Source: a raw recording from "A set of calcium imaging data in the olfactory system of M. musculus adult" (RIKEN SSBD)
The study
In vivo two-photon GCaMP imaging of the mouse olfactory system (sensory neuron cell bodies, their axon terminals in glomeruli, mitral/tufted cells), comparing activity during nasal airflow and during odors at several dilutions.

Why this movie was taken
It is one of many recordings in a mixture and concentration series pairing odor mixtures with continuous or periodic airflow. Here the odor is valeraldehyde + amyl acetate 'VALaa' 1:100000 (proportions unknown) with continuous airflow instead of sniff pulses, inferred from file labels; the odor itself may be pulsed. The field is olfactory bulb, mitral/tufted cells, probably dendrites in glomeruli (inferred); GCaMP variant not recorded. Both panels show the same 509 x 24 µm strip. Top: fluorescence in gray, lightly smoothed. Bottom: dF/F against the mean of 41-46 s, 4 µm blur: black no change, red +30%, yellow +80%, white +150% or more, blue -25%, cyan -50%. 188 frames, 0.106 s apart, each the mean of 3 scans, cover 41.0 to 60.8 s of a 315 s recording. Stimulus times are not recorded; the first of six presentations is inferred to start at about 48 s. No motion or bleaching correction; detector offset not subtracted. It was not selected for its content and may be uneventful.

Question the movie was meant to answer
Does fluorescence in the strip change around the inferred odor time under continuous airflow, and if so where, when and in which direction?

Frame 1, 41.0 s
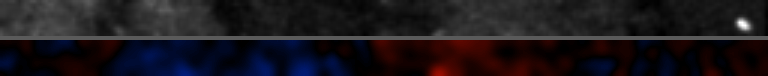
In the olfactory bulb, each glomerulus gathers the axons of sensory neurons sharing one receptor type. These axons release glutamate onto the apical dendrites of mitral and tufted cells, while periglomerular and other local interneurons restrain both sides. GCaMP reports calcium entering the mitral/tufted dendrites as they depolarise and spike, so fluorescence can rise with excitation or fall when inhibition silences ongoing firing. From other work, many sensory neurons also respond to airflow pressure, so moving air alone can drive this circuit. Here the valeraldehyde and amyl acetate mixture should arrive on continuous airflow, testing which glomeruli it excites or suppresses without sniff pulses.

About seven seconds before the inferred odor, the dendrites seem to be in a resting but not silent state. Diffuse patches roughly 70 µm across fit glomerular tufts, separated by dimmer neuropil. One patch and the dim tissue beside it sit slightly below their mean, while the fainter mid-strip patch sits modestly above. This opposite sign suggests separate ongoing activity rather than one shared drive, though noise or slight tissue motion could contribute. The compact spot, about 10 µm wide, is probably a heavily labelled cell body and shows little departure from baseline.

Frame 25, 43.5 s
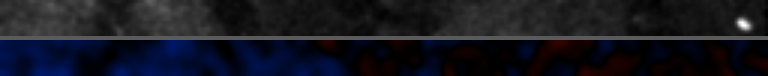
A single glomerulus fires a cluster of brief bursts on its own, more than five seconds before the inferred odor. Its mitral/tufted dendrites sit about 6% below their mean until 41.9 s, then GCaMP fluorescence rises at 42.1 s (+9%), 42.7 s (+17%, with some dendrites near +25%) and 43.1 s (+14%). It falls most of the way back between bursts and is slightly below baseline by 43.5 s. Each rise fills a patch about 65 µm wide with fairly sharp edges and is not matched in adjoining tissue, and the labelled cell body stays in place, which argues against tissue motion. The dim tissue is therefore better read as a weakly labelled glomerular tuft.

Such shared rises suggest that many dendrites were depolarised together. In other work, gap junctions, glutamate spillover and external tufted cells synchronise the cells of one glomerulus; in slices, external tufted cells burst rhythmically at about 2.6 Hz [PMC5776129], not far from the 0.4-0.6 s spacing here. Airflow-driven sensory input could equally have triggered them. The two brighter glomeruli end slightly below their mean, too weakly to infer inhibition. The mid-strip elevation was gone by 41.4 s, so it was also short-lived.

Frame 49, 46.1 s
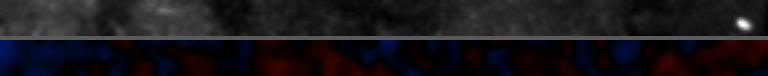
The bright neighbour of the end glomerulus fires first in this stretch, well before the inferred odor. Its mitral/tufted dendrites jump to about +18% across the tuft at 44.2-44.3 s, with some parts near +25%, and are about 8% below baseline at 44.5 s. The weakly labelled glomerulus joins with a smaller rise, about +10% at 44.3-44.4 s and near baseline by 44.6 s. The overlap is brief and the tissue elsewhere stays flat, so a shared sensory input to these two is possible, but separate local drives fit as well.

The bright neighbour also swings the other way: its whole tuft sinks to about -13% at 45.4-45.5 s while the end glomerulus stays near baseline, and it recovers by 45.7 s. A brief silencing of ongoing firing could do this, by local inhibition or a lull in sensory drive, and it happens here without odor. The end glomerulus changes by only about 5%.

The weakly labelled glomerulus drifts down to about -8% at 45.7-45.8 s and is slightly up at 46.1 s. Because its bursts raise the baseline average, that dip may just be the quiet state between bursts, not active inhibition.

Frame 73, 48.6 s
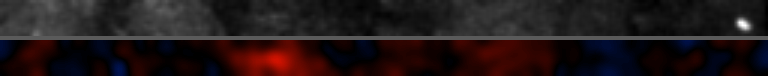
The weakly labelled glomerulus keeps bursting, but in clusters rather than on an even beat. Its mitral/tufted dendrites reach about +16% at 46.5 s, return to baseline at 46.7 s, rise again to about +13% at 46.9-47.0 s, and are quiet by 47.5 s before another burst of about +15% at 48.5-48.6 s. Since the first cluster, gaps between its bursts have ranged from about 0.4 to 2.2 s. In slices, external tufted cells burst at about 2.6 Hz [PMC5776129], so only the short gaps within a cluster resemble that pacemaker; the longer ones may reflect slow network depolarisation or variable sensory drive.

The tissue around the labelled cell body also wakes briefly, about +10% at 46.6-46.8 s across its tuft. It is back to baseline by 47.0 s, so this glomerulus has spontaneous input too.

The burst at 48.5-48.6 s follows the inferred odor onset but keeps its earlier strength, so I would not credit it to odor. The mid-strip glomerulus rises by only about 6% at 48.6 s, which must persist to count. The two bright glomeruli are about 8% below baseline at 46.5 s and again at 47.8 s, when the burster is quiet, so lateral inhibition from the burster is not supported.

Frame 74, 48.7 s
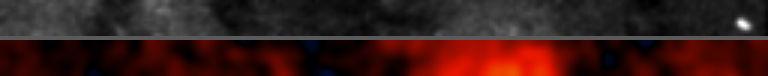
The mid-strip glomerulus is now strongly excited. Within a single 0.1 s step its dendrites go from about 6% above baseline to roughly +27% on average and above +35% in their brightest part, the largest rise so far, across a patch about 75 µm wide with a sharp edge facing the labelled cell body. The raw fluorescence brightens there too. Such a steep, shared rise suggests that many mitral/tufted dendrites took in calcium together, probably driven by a volley of glutamate from their sensory axons. The tuft around the labelled cell body starts to rise in the same step, to about +10%, and so does the flank of the mid-strip tuft nearer the rhythmic glomerulus. Input is thus reaching several places at once. It comes about 0.7 s after the inferred onset, a plausible delay for odor delivery and transduction, so this is the first good candidate for an odor response, though an ongoing burst is not excluded.

The rhythmic glomerulus falls to about +4% in the same step, ending a burst of its usual 0.2-0.3 s length; inhibition from its active neighbour is possible but not needed. The two bright glomeruli are faintly up, with no sign of suppression.

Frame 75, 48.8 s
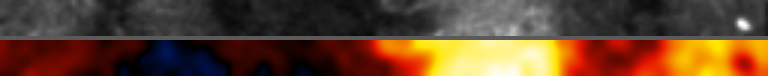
Several glomerular territories are now strongly excited, making an odor response much more likely than another spontaneous burst. Within about 0.1 s, the mid-strip glomerulus climbs from roughly +27% to +120%, far beyond any earlier burst, as calcium loads its mitral/tufted dendrites. The tuft around the labelled cell body goes from about +10% to +63%, and the flank toward the rhythmic glomerulus to about +40%, where a thin curved process, probably a dendrite, lights up. The tissue between the two main tufts gains only about 20%. That gap points to two glomeruli driven in parallel rather than activity spreading sideways. Both began to rise in the previous step, so any lead of the mid-strip tuft is shorter than one step; its larger signal probably reflects stronger sensory input.

The cell body rises much less than its surroundings, about +25%. It may not belong to the active tuft, or its high resting fluorescence may mask added calcium. It stays in place, which argues against motion.

The end glomerulus joins weakly at about +12%. Its bright neighbour is within a few percent of baseline, so there is no suppression to explain.

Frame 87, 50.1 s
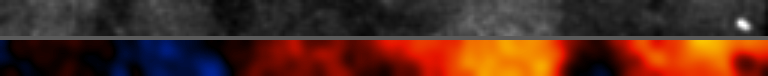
The excited glomeruli respond in two waves rather than one plateau. The mid-strip tuft peaks near 49.1 s at roughly +165%, sags to about +120% at 49.3-49.4 s, and peaks again at 49.6 s near +160%. The tuft around the cell body follows the same course, about +120%, +90% and +112%, and the end glomerulus does so weakly, about +24%, +14% and +21%. Waves shared by separate tufts and about 0.5 s apart suggest two volleys of sensory input, perhaps two odor pulses or a residual breathing rhythm. Afterwards the main tufts decline together, to about +55% and +47% by 50.1 s. Odor ending, receptor adaptation or feedback inhibition could contribute.

The tissue between the tufts rises to about +40%, shows the same two waves and returns to baseline, so much of its signal may be scattered or out-of-focus light. The bright neighbour rises briefly to about +14% near the first peak, then sinks to about -10% at 49.9-50.0 s, with edges matching its tuft. This is a possible suppression, but its dip of about -13% at 45.4 s, before any odor, was as deep.

The rhythmic glomerulus climbs to about +20% at 49.9 s while the others fall, so it has its own burst.

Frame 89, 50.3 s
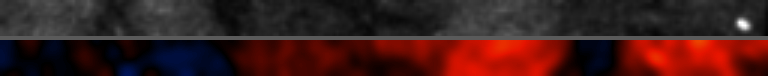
The odor-driven glomeruli are losing their drive: the mid-strip tuft falls from about +55% to +26% in 0.2 s, and the tuft around the labelled cell body from about +47% to +26%. Losing about half the signal this fast suggests that little new calcium is entering the mitral/tufted dendrites, so GCaMP is largely reporting clearance. The flank of the mid-strip tuft nearer the rhythmic glomerulus is lower, at about +10-15%, perhaps because it holds a sparser or less strongly driven set of dendrites. The rhythmic glomerulus also fades, to about +10%.

The bright neighbour is already recovering, from about -10% at 50.0 s to about -3%, so its dip lasted only about 0.3 s and lateral inhibition remains a guess. The tissue between the two excited glomeruli reaches baseline, about -3% and then 0%, while both are still well raised. Purely scattered light could not fade ahead of its sources, so that tissue probably also has its own faster clearance or a small decrease underneath.

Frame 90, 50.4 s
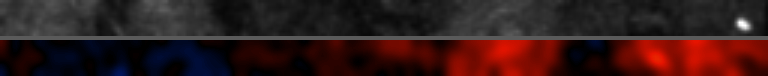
The mitral/tufted dendrites keep clearing calcium, and no new drive is evident. The mid-strip tuft slips from about +26% to +18%, its centre to about +20-24%. Its edge facing the rhythmic glomerulus falls fastest, roughly halving to about +6-14%, so the signal is shrinking toward the tuft's core. This extends the earlier loss on the same flank and fits dendrites there having received weaker or shorter input. The tuft around the labelled cell body fades more slowly, from about +26% to +21%, perhaps because its dendrites clear calcium later or keep a trace of drive.

The tissue between the two tufts stays at baseline. The bright neighbour is now only about 2% below baseline and the end glomerulus is at baseline, so the brief dip in the neighbour has ended and no lateral inhibition is visible at this moment. The rhythmic glomerulus subsides to about +3%.

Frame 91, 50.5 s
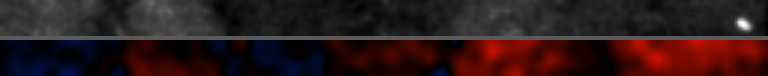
The odor-driven mitral/tufted dendrites are still clearing calcium, with no sign of a new volley. The mid-strip tuft falls to about +12% on average. Its centre holds near +15% while the edge facing the rhythmic glomerulus drops to between 0 and +10%, so the loss on that flank continues for another step and was not a one-frame flicker. Dendrites at the edge probably received the weaker input and reach baseline first. The tuft around the cell body is at about +17%, so it now slightly exceeds the mid-strip one, which supports its slower decline.

The bright neighbour moves from about -2% to +5% across its tuft, while the end glomerulus slips to about -3%. Release from inhibition could lift the neighbour, but it swings this much in quiet periods too. The rhythmic glomerulus is near baseline, with no new burst.

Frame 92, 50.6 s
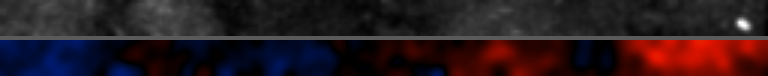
The two odor-driven glomeruli now part ways, which supports the view that they are separate units. Calcium keeps clearing from the mid-strip mitral/tufted dendrites, from about +12% to +8%, while the tuft around the labelled cell body stops fading and edges up from about +17% to +23% across its width. The gap between them is at baseline. A late trickle of sensory glutamate or a small local burst could hold up the second tuft, which also showed a brief rise of about 10% before odor; a gain this small in one 0.1 s step must persist to count as new drive.

The bright neighbour returns to baseline. The end glomerulus dips to about -7%, its second successive step below baseline; suppression there is possible but needs to last longer. The rhythmic glomerulus stays within about 5% of baseline.

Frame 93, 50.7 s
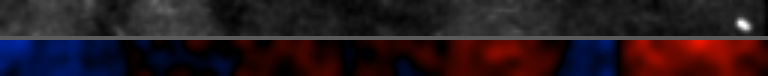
The tuft around the labelled cell body resumes clearing calcium, its mitral/tufted dendrites falling from about +23% to +15% across the tuft. The late rise did not last, so it was at most a brief flicker of input on a slow decay rather than sustained new drive. The mid-strip tuft holds at about +9%, so both odor-driven glomeruli carry only a residual signal.

The tissue between them drops to about -6% through its full depth, with sharp borders on both tufts. It reached the same level at 47.4-47.9 s, before the response, so local inhibition is possible but unproven.

The end glomerulus is about 8% below baseline, its third step of decline, across most of its tuft. Weak lateral inhibition could cause this, but it dipped nearly as far without strong activity nearby at 46.5 s. Its bright neighbour remains at baseline. The rhythmic glomerulus moves from slightly below to about +4%, too little to call a burst.

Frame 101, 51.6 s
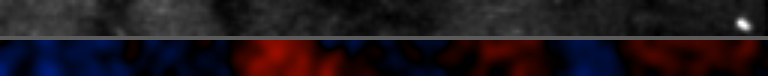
The rhythmic glomerulus begins another burst: its mitral/tufted dendrites hover within about 4% of baseline at 51.1-51.3 s, then rise to about +7% at 51.5 s and +12% at 51.6 s, filling the familiar patch. This comes about 1.7 s after the 49.9 s rise. Its earlier gaps already ranged from about 0.4 to 2.2 s, so this interval gives no sign that odor reset a clock.

The two odor-driven glomeruli keep a small, fading calcium tail. The mid-strip tuft holds near +8-11% and then slips to about +4%. The tuft around the labelled cell body dips to +8% at 51.1 s, rebounds to +17% at 51.3 s and falls to +5%, perhaps a small local burst but no sustained second response.

The end glomerulus stays about 6-11% below baseline until 51.4 s, then partly recovers, while its neighbour varies independently. Because it dims alone for about 0.8 s, lateral or after-response inhibition is possible, though slow focus drift is not excluded. The tissue between the odor-driven tufts also stays slightly below baseline, about -3 to -5%, as it did for half a second before the response.

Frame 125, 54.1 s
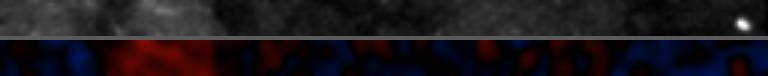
The neighbour of the end glomerulus bursts again. Its mitral/tufted dendrites sit about 2-9% below baseline for most of 52-53.9 s, then jump to about +8-10% at 54.0-54.1 s across the whole tuft, with sharp edges. This is weaker than its burst at 44.2 s before odor, so it needs no odor-related rebound to explain it; ongoing local drive or airflow-driven sensory input is enough. It comes six seconds after the inferred onset, too late to be a direct odor response.

The rhythmic glomerulus's burst flickers on at about +10-14% to 52.4 s and is gone by 52.7 s; a dip to about -7% follows at 53.7 s. The two bright glomeruli are 5-9% below baseline late in that burst, but across the quiet parts of the recording so far their signal is essentially unrelated to the rhythmic one, so lateral inhibition from it is not supported.

The mid-strip tuft keeps a tail of about +6-8% until about 53.4 s, then nears baseline, suggesting weak residual firing or slow clearance. The tuft around the cell body fades from brief rises of +8-9% to flickering around baseline.

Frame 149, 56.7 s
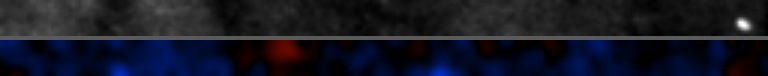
The rhythmic glomerulus fires one clear burst here: its mitral/tufted dendrites rise across the tuft to about +12% at 54.8 s and are back near baseline by 55.0 s, with a weaker rise of about +6% at 56.5-56.6 s. At 56.7 s only a part of it, about +10%, is still raised. Its activity is thus sparser than before odor.

The bright neighbour of the end glomerulus ends its own burst, falling from about +5% at 54.2-54.4 s to -7% by 54.6 s. It rises to about +7% at 55.5 s, then dips alone to about -14% at 55.9-56.0 s, with edges matching the tuft and the end glomerulus near baseline. Local inhibition or a pause in ongoing firing would explain that isolated dip better than focus drift; the dip at 45.4 s shows it does not need odor. It sinks again to about -10% at 56.4-56.6 s.

Both odor-driven glomeruli are near or slightly below baseline, the mid-strip tuft about -3 to -6% from 55.3 s, with no renewed response, so their calcium has essentially cleared. Slow bleaching or drift probably adds to this slight sag.

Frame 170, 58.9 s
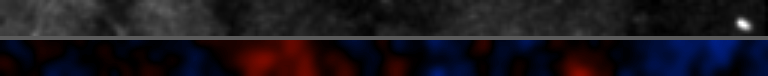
The bright neighbour of the end glomerulus bursts twice in quick succession. Its mitral/tufted dendrites reach about +11% at 57.7 s, fall to -6% at 58.1 s, reach about +9% at 58.2 s and sink to about -11% at 58.5 s, staying near -8% to 58.8 s. The end glomerulus, about 10% lower throughout, rises and falls with it in this stretch, so both may be following a shared sensory input. In companion recordings of the same field with pulsed airflow, these two tufts follow each air pulse strongly, so airflow-driven input is a good candidate. The dip afterward fits a lull in that input, inhibition or a pause in firing.

The rhythmic glomerulus only flickers, to about +7% at 57.1 s, +6% at 57.5 s and +4% at 58.2 s, before a clearer partial burst of about +9% at 58.9 s. These are weaker than its bursts before odor and have no fixed spacing, which fits irregular local or sensory drive.

The odor-driven glomeruli show no second response, staying about 1-7% below baseline. A small patch beside the mid-strip tuft rises by about 7% at 58.9 s in a single step and has yet to persist.

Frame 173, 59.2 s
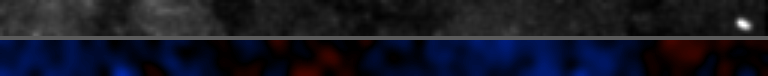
The rhythmic glomerulus ends its burst and quickly clears calcium: its mitral/tufted dendrites are at about +6% at 59.0 s, with part of the tuft still near +13%, and close to baseline at 59.1-59.2 s, leaving only faint patches. Drive probably stopped around 59.0 s, whether through interneuron feedback, exhaustion of an intrinsic burst or loss of sensory input. This is another brief event, consistent with irregular bursting.

At 59.1 s the bright neighbour slips to about -7%, and the mid-strip tuft, the tissue beside it and the tuft near the labelled cell body each fall to about -5%. So broad a dip is better explained by slight focus change, bleaching or a shared lull in input than by lateral inhibition from one fading glomerulus.

The small rise beside the mid-strip tuft is weak at 59.0 s and gone by 59.1 s, so it was probably not a response; the mid-strip tuft ends about 7% below baseline. Tissue near the cell body turns faintly positive, about +3%, at 59.2 s, a single-step change too small to call a response.

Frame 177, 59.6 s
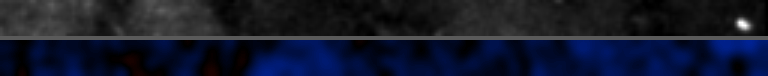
The bright neighbour of the end glomerulus fires another brief burst. Its mitral/tufted dendrites go from baseline at 59.3 s to about +10% at 59.4 s, hold near +6% at 59.5 s, and are just below baseline at 59.7 s. The rise fills the tuft while the end glomerulus stays about 4-9% below baseline, so a local drive is more likely than a focus shift. So short an event suggests a brief volley that ended on its own or was cut off by periglomerular inhibition; a return within about 0.2 s is fast for many GCaMP variants.

The rhythmic glomerulus is flat at 59.3 s, then sinks to about -8% across its tuft by 59.6 s. Inhibition from its active neighbour is possible, but the two usually vary independently and most of the strip is dimming too, so drift or bleaching remains open.

The faint rise near the labelled cell body, about +2%, lasts to 59.4 s, then reverses to about -7%. It was too weak to be a second odor response.

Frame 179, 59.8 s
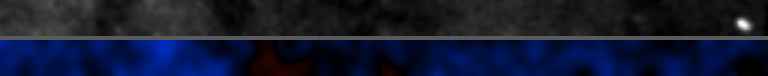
The bright neighbour of the end glomerulus drops below baseline after its burst: its mitral/tufted dendrites go from about -2% to -10% at 59.8 s and -12% at 59.9 s, with parts of the tuft near -16%. Recurrent periglomerular inhibition or an afterhyperpolarisation could silence ongoing spiking that way. However, its dips after bursts have not been clearly deeper than those at other times, and comparably deep ones occurred with no burst shortly before, at 45.4 and 56.0 s, so a post-burst pause is not established. The end glomerulus is also at about -8 to -10% and the odor-driven tufts at about -6 to -8%, so slow drift or bleaching probably contributes.

The rhythmic glomerulus moves the opposite way in the last step, from about -9% to baseline, with a small part near +4%. That could be the start of another burst, but it must persist and fill the tuft. Its rise argues against a focus shift dimming every tuft equally.

The odor-driven glomeruli show no second response.

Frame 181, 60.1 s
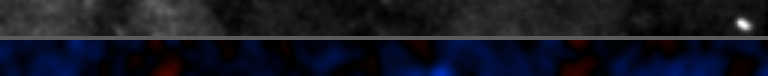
The bright neighbour of the end glomerulus recovers from its dip: its mitral/tufted dendrites climb from about -12% to -3% at 60.0 s and to baseline at 60.1 s, with a small part slightly raised. A trough of only about 0.2-0.3 s suits a short pause in firing or a short lull in sensory drive, with firing then resuming. Slow bleaching would not reverse like this. Both halves of this tuft rise and fall together throughout, so the dip is a real change of the whole tuft rather than scattered noise. The partial rise is too small to call a burst.

The rhythmic glomerulus does not follow up its partial rise: it stays within about 2% of baseline at 60.0 and 60.1 s, with only a few patches slightly raised. There is therefore no exchange of activity with its neighbour to explain.

The end glomerulus stays about 5% below baseline. The odor-driven tufts show only scattered flicker a few percent below baseline, with no second response.

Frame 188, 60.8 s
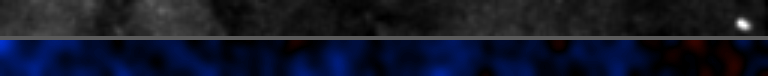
The bright neighbour of the end glomerulus pauses again, this time without a burst just before it. Its mitral/tufted dendrites are near baseline at 60.2 s, fall to about -10% at 60.3 s and about -15% at 60.4-60.5 s across the whole tuft, with parts near -20%, then return to baseline by 60.6 s. This is its deepest dip, though those at 45.4 and 56.0 s came close. Ongoing firing was probably silenced for about 0.3 s, by local inhibition or a lull in airflow-driven input; the quick recovery rules out bleaching. Because no burst preceded it, a post-burst pause cannot explain every dip.

The rhythmic glomerulus stays within about 5% of baseline, so there is no sign that it inhibits its neighbour. The end glomerulus stays about 3-10% below baseline.

The odor-driven tufts end near or slightly below baseline. The movie therefore shows one strong, transient excitation of two main glomeruli near the inferred odor time, with a weaker one at the end of the strip, amid weaker ongoing local activity.

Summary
Each glomerulus pools sensory axons carrying one receptor type, and their glutamate excites mitral/tufted dendrites under local inhibitory control. From 41.0 to 48.6 s, GCaMP showed a restless network: a weakly labelled glomerulus fired brief bursts of about 10-17% at 42.1, 42.7, 43.1, 44.3, 46.5, 47.0 and 48.5 s, and its bright neighbour burst to about +18% at 44.2 s. From 48.7 s the mid-strip glomerulus and the tuft around the labelled cell body were excited together, reaching about +120% and +63% at 48.8 s. Both then showed two waves, peaking near 49.1 and 49.6 s, at roughly +165% and +160% in the mid-strip tuft and about +120% and +112% around the cell body. The end glomerulus followed weakly, to about +24%. From 49.7 s calcium cleared, leaving a tail of a few percent that was gone by about 54 s. Local bursting continued, weaker in the weakly labelled glomerulus, while the bright neighbour burst to about +10% at 54.1, 57.7, 58.2 and 59.4 s. Most of the strip ended about 4-5% below baseline, so drift or bleaching probably contributes to late dips.

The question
The movie answers partly. Fluorescence clearly rises from 48.7 s, about 0.7 s after the inferred odor time, mainly in two glomerular territories: mid-strip and around the labelled cell body. The frames at 48.7-49.1 s show the rise, 49.7-50.6 s the decline. These increases dwarf all other activity. Three companion recordings of the same field, with related mixture labels and continuous or pulsed airflow, show the same territories responding at 48.7-49.5 s, again in two waves 0.5-0.6 s apart, so an odor response is very likely. Decreases were small: the bright neighbour reached about -10% at 49.9-50.0 s, but dipped to about -13% before odor and -15% long after. Suppression is therefore unproven. With pulsed airflow, the two bright glomeruli follow each air pulse at 1.67 Hz by roughly 15-23%; here that rhythm is almost absent outside the response. Exact odor latency remains unknown because stimulus times were not recorded.

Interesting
1. The response had two waves about 0.5 s apart in every responding tuft, even under continuous airflow. Two odor pulses or a residual breathing rhythm could cause this. Confidence is high for the waves, low for the cause. Recording odor concentration at the nose together with respiration would separate these.

2. The bright neighbour swings by up to about +18% and -15% as a whole tuft, independently of the weakly labelled one. Its dips are not reliably tied to its own bursts. Ongoing firing may be briefly silenced by inhibition, or airflow-driven input may fluctuate; in other work, strong lateral inhibition onto mitral/tufted cells was scarce, arriving from about 5% of surrounding glomeruli on average [PMC6367436]. Confidence is high for the swings, low for the mechanism. Stopping airflow, then local GABA receptor block, would test it.

3. The mid-strip and cell-body tufts rose almost together, with any mid-strip lead at most about 0.04 s, but the latter was weaker and faded slightly more slowly. They may differ in affinity or prefer one component. Confidence is moderate for separate units, low for affinity. Presenting valeraldehyde and amyl acetate separately across dilutions, while imaging sensory terminals faster, would test this.

